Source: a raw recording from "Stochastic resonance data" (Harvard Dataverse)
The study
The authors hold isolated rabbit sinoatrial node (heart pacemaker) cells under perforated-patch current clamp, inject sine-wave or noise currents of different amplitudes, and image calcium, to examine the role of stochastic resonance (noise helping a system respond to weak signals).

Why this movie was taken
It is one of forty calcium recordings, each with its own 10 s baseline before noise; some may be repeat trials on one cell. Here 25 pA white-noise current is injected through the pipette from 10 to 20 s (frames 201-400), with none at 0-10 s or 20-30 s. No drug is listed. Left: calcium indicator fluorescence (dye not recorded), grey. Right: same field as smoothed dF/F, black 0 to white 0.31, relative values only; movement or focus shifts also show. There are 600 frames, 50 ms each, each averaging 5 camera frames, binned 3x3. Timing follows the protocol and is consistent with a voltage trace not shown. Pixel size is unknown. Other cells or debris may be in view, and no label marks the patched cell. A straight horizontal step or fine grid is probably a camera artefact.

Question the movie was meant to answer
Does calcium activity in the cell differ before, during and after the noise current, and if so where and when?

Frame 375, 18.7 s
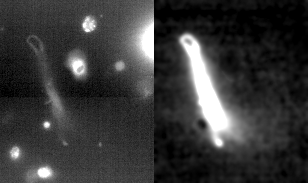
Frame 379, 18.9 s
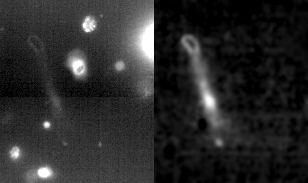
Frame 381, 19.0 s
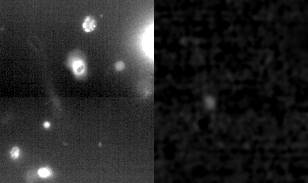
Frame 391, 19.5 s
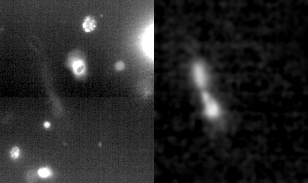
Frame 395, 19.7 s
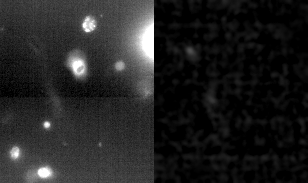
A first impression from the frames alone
Second release looks like two foci that fill in between and then spread to both ends. Frames: at 19.5 s two bright lobes, in shaft and lower body, are joined by a narrower, dimmer mid-cell neck. By 19.6 s the lobes have faded and the mid-cell spot is brightest, with both ends now lit, and a spot near the upper end is left at 19.7 s. The notes describe a shift from lower body toward upper end. The lobed shape adds another reading: two release sites, with fronts meeting in mid-cell and also moving outward. Inference: this would be calcium-led release, unlike the synchronous first transient less than a second earlier. The mid-cell spot lies at the camera step, but the step line is far fainter than the spot.

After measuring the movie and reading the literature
Second calcium release is patchy and spreads
In one heart pacemaker cell, about 0.7 s after a calcium flash that lit the whole cell at once, a weaker release began at the lower end, lit two bright regions with a dimmer stretch between them, and reached the upper end last: a patchy, travelling release of a kind already described in these cells.

The test that would decide between two release sites and one jumping front, a kymograph of unaveraged frames with voltage, cannot be run on this deposit as decoded. What follows is one event in one cell.

The cell is silent for 18 s, then gives a bright transient whose half-rise falls between frames 373.43 and 373.62 at every sampled position. That fits an action potential, but voltage is not shown. About 0.70 s later comes a weaker release. It begins as a blurred glow at lower right (z 8.0 at frame 388), moves into the lower body (z 30 at 390) and appears in the shaft (z 25 at 391), with a dimmer stretch between. Relative to the first transient, frame 391 reads 0.53 in the shaft, 0.11 in the neck, 0.38 in the body. The tail peaks at 392, the neck at 393, the upper end at 394. The camera step does not explain the neck spot.

So the lobes, the late neck spot and the lit ends are real. The order in the title is not quite right: the lower region leads, the neck is already lit with the lobes and rises a second time at 393, and the tail peaks before the neck.

Two sites? With half-peak onset the neck lags the shoulder by 0.34 frame and the body by 0.41. With a fixed threshold the lag is weaker, and using only the rise to frame 390 it vanishes against the body (-0.02) and is uncertain against the shoulder (0.17, -0.04 to 0.92). Every gap is under one frame, and averaging could hide a fast front crossing a weak neck. I keep two sites at about 45%.

The wider pattern is ordinary. In three other movies 8 of 12 isolated transients were followed by a local event at 0.5-0.9 s; chance was low in 574 and 611 but 0.41 in 593. Movie 574 repeats the two-region pattern. Some releases in 593 precede any noise current, so noise is not required. Delayed regenerative store release is the best reading (about 80%); its mechanism is inferred.

The source (PMC13174630) reports larger release paths under noise in dormant cells, but the text read does not describe this sequence, and its figures, videos and supplement could not be seen. PMC5500000, opened, already tracks propagation, splitting, merging and collision of such releases in rabbit cells. What is left is one further instance, with a longer delay than the roughly 300 ms of beating cells (PMC5612473), which is unsurprising in a quiet cell.

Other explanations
1. One propagating release from lower end to upper end, skipping or weakly engaging the neck (saltatory). For: overall order lower right, body, shaft, upper end; neck response stays near 0.10-0.11 of the first transient at its minimum in frames 390-393, as a weak region would; no neck delay to frame 390. Against: neck onset later than both sides in the wider windows; similar two-region pattern in 574. About 40%, and not separable from two sites at 50 ms.

2. Depolarisation by the noise current with uneven recovery of release sites, no travelling front. For: noise is on; body and shaft rise within a frame. Against: 0.28 s onset spread and late upper end; 593 shows delayed local release without noise. About 10% as sole cause; untestable without voltage.

3. Camera step, row noise, movement or focus. Against: flat background rows, both panels agree, similar events in other movies. Under 2%.

4. A second cell overlapping at lower right. For: the first glow is blurred. Against: that region also lights with the cell at 374-376. About 5%; it would not explain the shaft lobe.

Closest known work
Nearest: PMC5500000 (opened): 2D imaging of local calcium releases in rabbit and guinea-pig pacemaker cells, tracking birth, propagation, splitting, merging and collision. Same: multi-site, propagating, merging releases in isolated rabbit cells. Differs: spontaneously beating cells, no noise current. Left as new: only this instance, a delayed patchy release after an isolated transient in an otherwise quiet cell.

PMC13174630 (source, opened in parts): noise enlarges release path areas in dormant cells; this sequence is not in the text read.

PMC5612473 (opened, passages): release about 302 ms after the prior transient in rabbit and 321 ms in guinea-pig beating cells. Same: delayed release. Differs: about 0.6-0.75 s here, in slow or quiescent cells.

PMC11592670 (opened, passages): saltatory wavelets through the ryanodine-receptor cluster network in rabbit cells, mainly structure and model.

PMC8063038 (opened, passages): dormant guinea-pig cells; calls local releases propagating wavelets.

PMC3656860 (search result only): modelled timing of spontaneous release; not opened.

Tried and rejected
Camera-step origin of the neck spot: rejected, background rows flat. Thin mid-cell explaining the dip: rejected, the dip deepens after dividing by the first transient. Display clipping of the lobes: the grey panel agrees. Frame-387 shoulder spark as proof of a second site: rejected, z 3.0 against a quiet maximum of 3.1. Robust neck delay: not upheld, absent when only the rise to 390 is used. Delayed release in 593 as a clear effect of the preceding beat: not upheld, chance rate 0.41. The count for 574 includes a transient at 395 that the detector probably merged with later beats, so that denominator is approximate. Speed in micrometres: not given, pixel size unknown. The first script for the other movies failed, rerun in a check.

Could averaging make it? Five-frame averaging, 3x3 binning and dF/F smoothing blur fronts in space and time and could hide a fast front crossing the neck, making one jumping release look like two. They would not by themselves create a dim gap between lobes. Widefield blur does affect the lower start. Neighbouring dF/F frames at 390-392 correlate at 0.85-0.91, so they are not independent time points.

